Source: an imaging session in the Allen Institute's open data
# A thin band for fast motion, in a visual cortex that kept responding while the mouse seemed to doze

The upper layers of mouse visual cortex are often treated as one sheet. In this mouse, the cells that answered fast motion were concentrated at one level. Excitatory cells between 185 and 235 µm deep were, taken together, about three times as active during fast gratings as during slow ones, because a minority responded strongly. The cells above them and the cells just 25 µm below did the opposite, and the fastest gratings pushed them below their resting level.

The mouse also supplied an experiment that nobody planned. Fourteen times, while it sat still, the whole tissue slowly darkened and then brightened again, usually as the animal stirred. One of these events lasted over two minutes and had the outline of a bout of rapid eye movement (REM) sleep. Normally quiet neurons began to fire. Yet the cortex went on reporting the direction of the gratings as accurately as before. Sleep is an inference here, because no brain waves, muscle tone or pupil measurements were available.

## The circuit and the experiment

Excitatory neurons of layer 2/3 in primary visual cortex receive input from layer 4, from the thalamus and from each other, and send their output to other cortical areas. They fire sparsely, under strong local inhibition. In this 16-week-old female, excitatory cells of the Cux2 class, which occupy layers 2 to 4, carried the calcium indicator GCaMP6f. A two-photon microscope followed eight planes, nominally 85 to 260 µm deep, in one column 400 µm wide. It sampled each plane 9.5 times a second for 63 minutes.

There were 639 cell bodies, counting once any cell seen in two planes. A "transient" below means a clear flash of calcium, probably a burst of spikes. The median cell produced one every two to three minutes. "Neuropil" is the mesh of labelled axons and dendrites between the cell bodies, and its glow has been removed from the cell signals.

The head-fixed mouse had no task, and ran on its wheel for only 6% of the time. It saw two-second gratings drifting in eight directions, separated by one second of grey. Two blocks varied contrast from 5 to 80% at a drift rate of 1 Hz. Two varied drift rate from 1 to 15 Hz, or 25 to 375 degrees per second, at 80% contrast. Six minutes of grey screen divided the session in half.

The standard properties were present. Activity depended on the grating in 64% of cells. In 142 cells (22%), called reliable below, the pattern of preferences repeated well between the two halves of the session. Of these, 97 favoured one direction over its opposite by more than three to one. The population identified the direction of a single 1 Hz grating on 98% of held-out trials at 80% contrast, and on 52% at 5% contrast, where chance is 12.5%.

## Speed divides the column

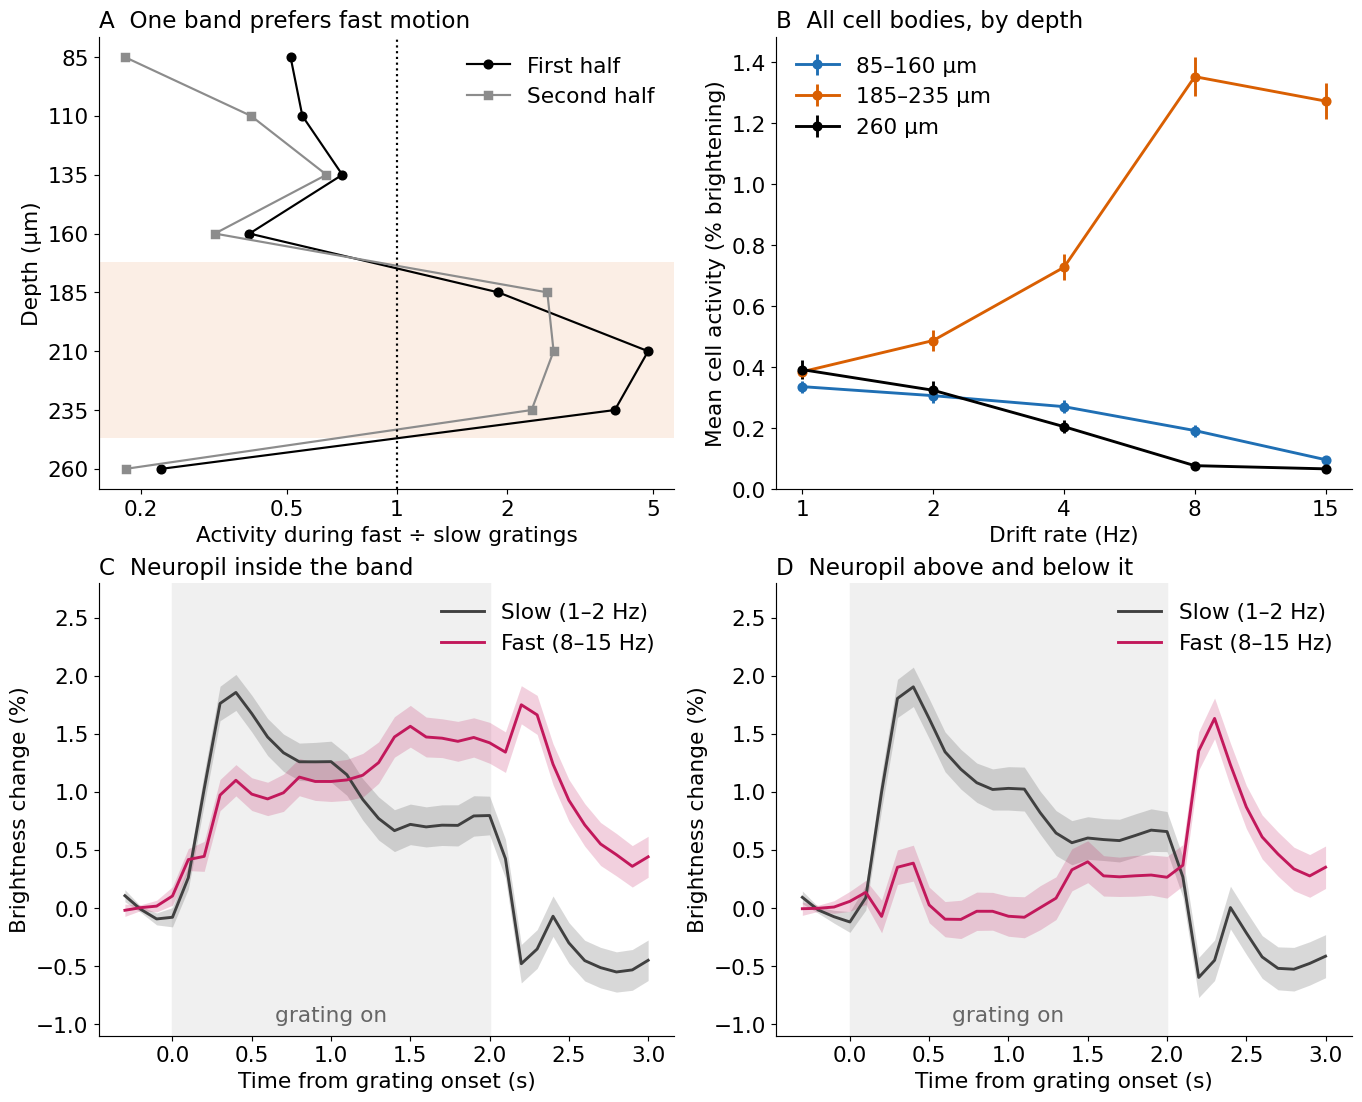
**1. Cells that prefer fast motion gather in a band three planes thick.** At 185, 210 and 235 µm, fast gratings (8 and 15 Hz) evoked 2.2, 3.4 and 3.0 times the activity that slow gratings (1 and 2 Hz) did. In the four planes above, this ratio was between 0.36 and 0.68. At 260 µm it was 0.20. The profile appeared in both halves of the session, about half an hour apart (panel A).

A minority of cells made the difference. Forty-nine reliable cells peaked at 8 or 15 Hz, and 44 of them lay in the band, mostly at 210 and 235 µm. They were 48% of the reliable cells inside it and 10% of those outside. These 49 cells, 8% of the population, produced 73% of all activity at 8 Hz but only 6% at 1 Hz. Their median response at 1 Hz was 2% of their peak, so an experiment using only slow gratings would have passed most of them over. They were spread across the field, covered all eight directions, and were mixed with neighbours that preferred slow motion.

One of the most dependable, at 210 µm, answered all 15 presentations of its preferred 8 Hz grating, brightening by 135% on average. The opposite direction gave 3%. Halving the speed gave 13%.

The band is not a product of running, since the ratios come from a still mouse. Without its five strongest cells it still favoured fast gratings 2.2 to one, but without the strongest 20 of its roughly 280 it had no preference. Planes at 135 and 210 µm were imaged at the same instant and had opposite preferences. The neuropil, which involves no choice of cells, also leaned furthest towards fast motion at 210 µm.

In other work, the typical neuron in this area prefers about 3 Hz (Camillo and colleagues, 2020, in anaesthetised mice). Deeper layer 2/3 cells are known to receive more input from layer 4 and to respond more robustly, but this has been described as a smooth gradient (Weiler and colleagues, 2022). A smooth gradient alone would not produce the reversal at 260 µm. My guess is that the band is the floor of layer 2/3, sampling a fast input stream, and that the deepest plane enters layer 4. No anatomy confirms that boundary, and the lower edge rests on a single plane.

**2. The fastest motion suppresses the cells it does not drive, and its end releases some.** During 15 Hz gratings, cells above and below the band fell to 37% of their activity on blank trials, when the screen stayed grey. The band was not spared: the three quarters of its cells that fast gratings did not drive fell to 39%, on held-out trials.

The neuropil outside the band answered slow gratings at their start, with a rise of nearly 2%. It answered fast gratings mainly at their end, jumping by 1.1% and peaking 0.3 seconds after the screen went grey (panel D). When a slow grating ended, it fell by 1.0%.

About 30 cell bodies in the column behaved the same way. They were nearly silent during fast gratings and fired just afterwards. On held-out trials they brightened by about 4% after a 15 Hz grating, against 2% on blank trials and 0.7% after a 1 Hz grating. Part of the jump is therefore a return to rest, and part is an overshoot.

One possible mechanism is inhibition that can follow fast motion when excitation cannot, with a rebound when it lifts. The data give no sign that the fast cells recruit this inhibition themselves. Trials on which they fired harder did not show deeper suppression elsewhere (correlation +0.10, not significant). An inhibitory drive arriving in parallel, or a withdrawal of excitation upstream, would fit as well.

## Something like sleep

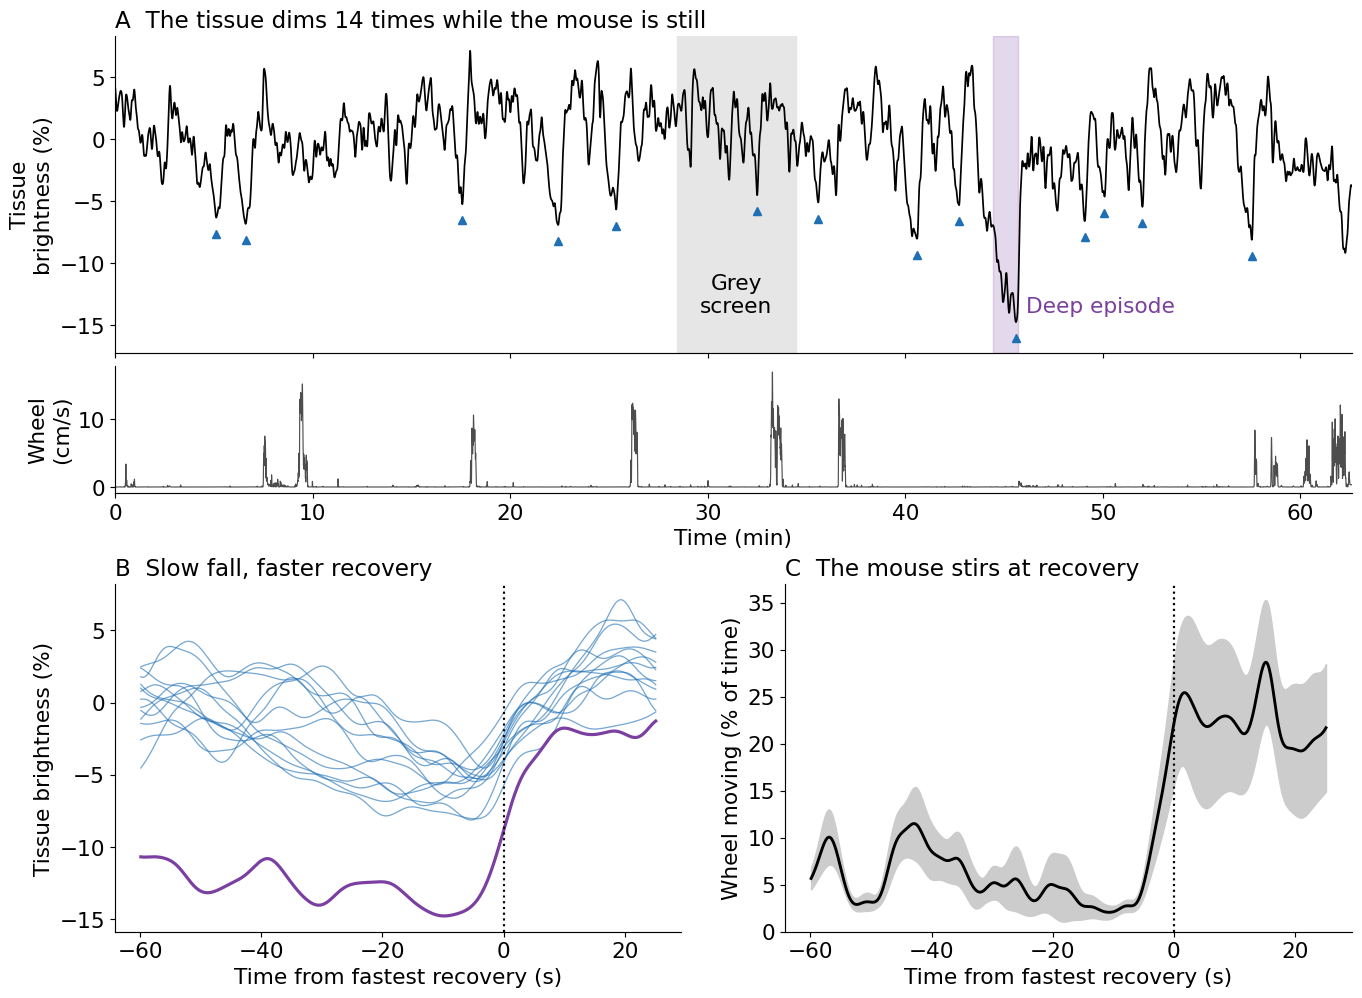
**3. The tissue darkens during stillness and recovers as the mouse stirs.** The 14 dimmings together filled 15% of the session. The median one lowered neuropil brightness by 6% and lasted 33 seconds. They fell more slowly than they recovered, with medians of 22 and 9 seconds. In 13 of the 14, movements of the wheel, mostly tiny, became more frequent at the recovery.

The event around minute 45 was in a class of its own. Brightness sank for almost two minutes, to 15% below normal. Most of the loss was then regained in six seconds, and the wheel jerked just after the recovery began. Virtually every cell body dimmed. The loss grew with depth, from 11% in the top plane to 14–15% in the lower ones. A slip of focus is an unlikely cause, because it should brighten some cells while darkening others. So is a lull in neuropil activity, because bright cell bodies at rest dimmed at least as much as their surroundings.

Blood is the probable cause. Widening vessels absorb light and darken two-photon images, even when the fluorescent label is insensitive to activity (Yogesh and colleagues, 2025). Head-fixed mice often fall asleep, and can do so with their eyes open. Arterioles in their somatosensory cortex widen by about 9% in non-REM sleep and 33% in REM sleep, then constrict within seconds of waking (Turner and colleagues, 2020). That sequence matches what happened here: repeated shallow dimmings, one that continued to more than twice the usual depth, and an abrupt end with movement.

Two observations call for caution. The neuropil showed no increase in 0.5–4 Hz fluctuations during the shallow dimmings, as the slow waves of non-REM sleep might have produced. And a further dimming, of 9%, came in the last minute while the mouse was running. Darkening alone therefore does not prove sleep.

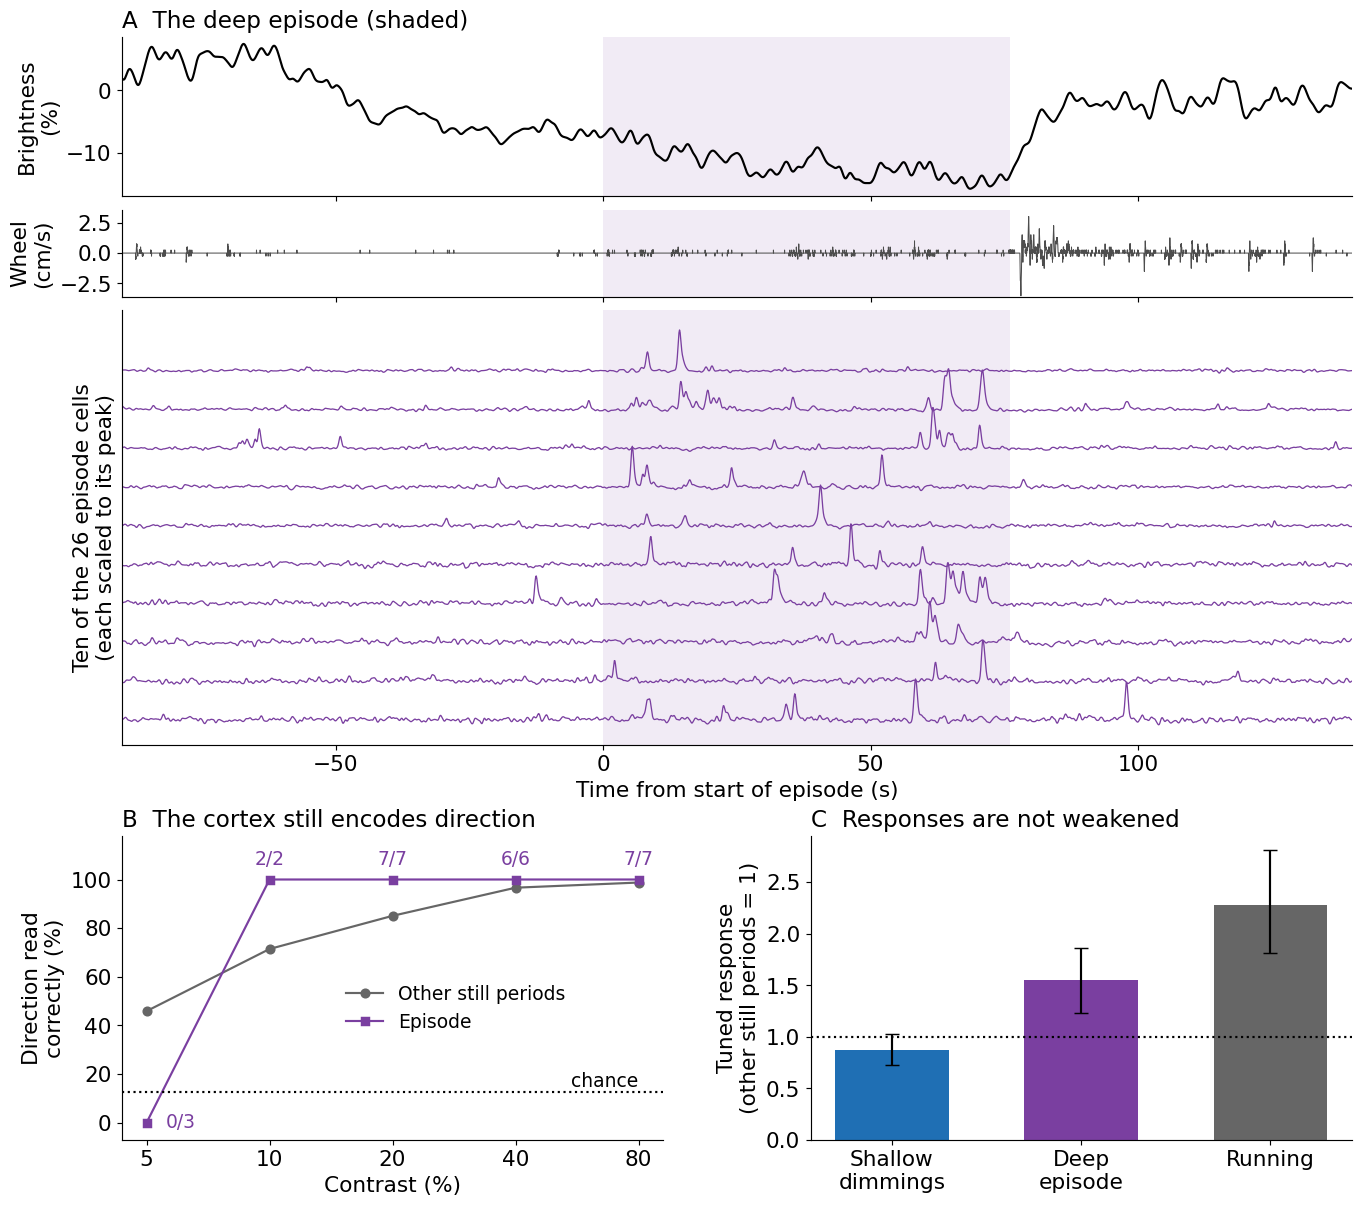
**4. The deep episode has its own active cells.** In the final 76 seconds of the long dimming, a window picked after the fact that I call the deep episode, the neurons became more active as the tissue grew darker. They produced 0.95 transients per cell per minute, against 0.50 in other still periods with the same kind of gratings. No comparable stretch exceeded 0.63.

Twenty-six cells were more active during the episode than in any other stretch of that length in the session. Still stretches with the same gratings typically had one such cell, and at most seven, although a stretch with running on the grey screen had about as many as the episode. One neuron at 85 µm fired five transients in those 76 seconds and four in the remaining hour. Cells singled out in half of the episode fired at about five times their usual rate in the other half. The shallow dimmings did not recruit the 26 cells. Twenty-one of them lay at 185 µm or above, a modest bias, since 56% of all cells did.

This was not the pattern of a running mouse. Running raised activity in 83 cells and favoured much the same cells from bout to bout (correlation 0.62). But a cell's change during running said nothing about its change during the episode (correlation 0.00). The wheel trembled slightly during the episode, with less than a millimetre of net travel. Activity loosely followed these tremors over seconds (correlation about 0.3), but the transients were not tightly locked to them and had the normal shape of calcium signals.

REM sleep is known to combine high acetylcholine with very low noradrenaline, whereas running raises both. That difference could favour different pyramidal cells, and the tremors could be sleep twitches. Both ideas are guesses. One result points the other way: layer 2/3 pyramidal cells have been reported to lower their activity in verified REM sleep (Niethard and colleagues, 2021). The continuing gratings might explain the difference, or this may have been another state altogether.

**5. The code for direction survives the episode.** Twenty-five gratings, all at 1 Hz, appeared during the episode. A readout of the population, built only from trials outside it, named the direction of 22. At the same contrasts, other still periods would predict 21.5. It was right on all 22 gratings of 10% contrast or more, and wrong on all three at 5%. The cells thus kept their usual preferences, and the eye must have been at least partly open.

Tuned responses were, if anything, larger. They reached 1.55 times their size in other still periods, with a 95% interval of 1.23 to 1.86. The factor was 1.37 without allowing for the darkening, and only 1.15 when the strongest responders were given most weight. Other still stretches ranged from 0.73 to 1.39, so the preservation is firmer than the increase. For comparison, running multiplied these responses by 2.3. The shallow dimmings left them at 0.87 of normal, and direction was still read correctly on 84% of trials across all contrasts.

If this was sleep, then the path from retina through thalamus to layer 2/3 stayed open, at least for slow gratings. But intact responses are also just what an awake mouse would give. Raised acetylcholine could account for their strength, as could a change in pupil size. All of this rests on one episode.

## The cells that gratings silence

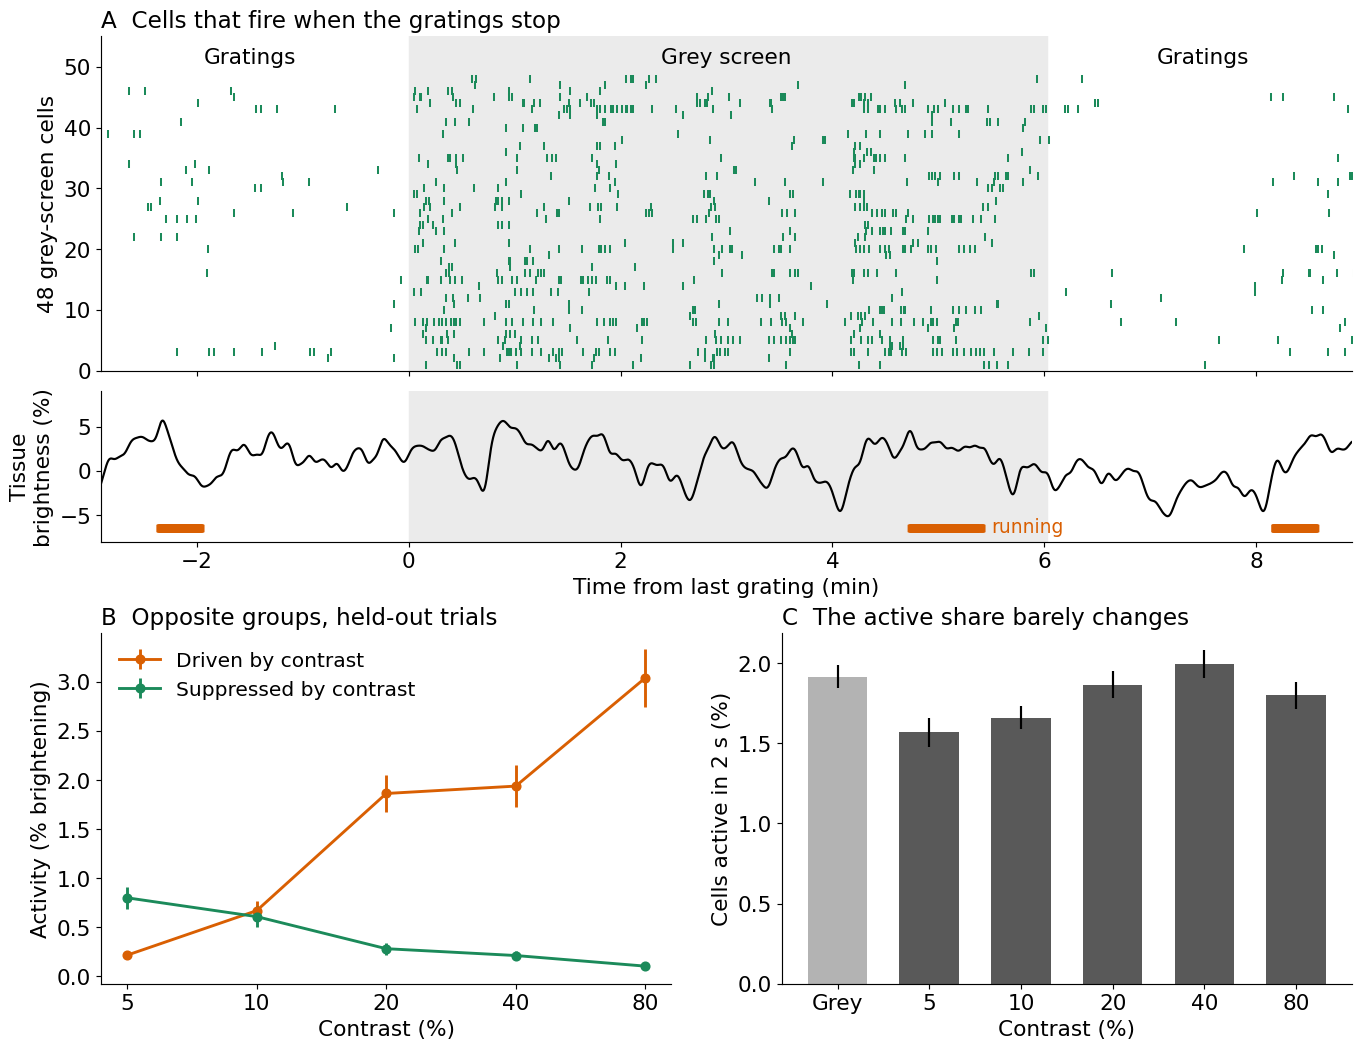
**6. Gratings change which cells fire much more than how many.** With the mouse still, the population produced 0.58 transients per cell per minute on the long grey screen and 0.55 during the grating blocks. In any two seconds, 1.9% of cells were active on grey, and between 1.6 and 2.0% were active during slow gratings of any contrast (panel C).

Beneath this steady total, cells traded places. Forty-eight cells (7.5%) fired more than four times as often on the grey screen as during the grating blocks, where other stretches of that length typically had fewer than ten such cells. Their rate rose from 0.3 to 2.4 transients a minute, and the preference remained more than threefold in held-out data. They started within seconds of the last grating and stopped when the gratings returned. None was among the 142 reliable grating cells. They were quiet in the 20 seconds of grey that opened the session, so an after-effect of the gratings may contribute.

Contrast produced a graded exchange of the same kind (panel B). As it rose from 5 to 80%, about 17 cells increased their activity fourteenfold, while about 30 fell to one seventh, both measured on held-out trials. These counts are rough, and either group could be the larger, because weak suppression is hard to separate from the neuropil glow. The suppressed group was more active still on plain grey, so as a group it was not being driven by faint gratings.

The probable mechanism is normalisation: a stimulus excites a few well-matched cells and recruits inhibition that quiets the rest. Somatostatin interneurons, which respond at high contrast, are candidates (Millman and colleagues, 2020). That study also found that Cux2 cells as a population responded more strongly to low contrast than to high, particularly during running. This mostly stationary mouse did not reproduce that. Its mean activity peaked at 20 to 40% contrast, with no consistent difference between the lowest contrast and the highest.

**7. The grey-screen cells follow the slow cycle of the tissue.** On the grey screen, these 48 cells fired in waves a little under a minute apart, each matching a bright phase of the tissue (panel A). Their joint activity correlated with brightness at 0.70, whereas time-shifted comparisons reached at most 0.42. They produced 3.8 transients a minute in the brightest third of the time and 1.1 in the dimmest third, all without running. The remaining cells hardly changed, at 0.44 against 0.40. Better visibility in bright phases cannot explain so selective an effect.

The cells recruited by running showed a weaker version during the grating blocks. Even with the mouse still, they fired 1.05 transients a minute in bright phases and 0.63 in dim ones, while other cells stayed at 0.5. One extreme running cell, at 160 µm, fired 40 of its 70 transients in the 7% of the session spent in or next to running.

These links suggest that the slow brightness cycle reflects a real change of brain state. My reading is that the grey-screen cells receive an internal drive that rises with arousal, and that the inhibition evoked by gratings usually masks it.

## What this column suggests

A count of transients in these 639 cells would show a quiet population that cares little whether a grating is on the screen. The cells themselves show a layer in which small groups take turns. Fast motion drives a minority near 210 µm, hard enough to double the column's mean calcium signal, and suppresses many others, inside the band and out. A blank screen releases another group, which waxes and wanes with the animal's apparent arousal. A sleep-like state recruits yet another, without disturbing the code for direction.

This is one column in one mouse. The band repeated within the hour, but other animals must show whether it is a general feature of the cortex. Because stripe width was fixed, it could reflect a preference for flicker rate as much as for speed. The sleep reading needs a recording with brain waves and muscle tone. Whatever the state was, good visual responses in this cortex gave no warning that the animal had entered it.

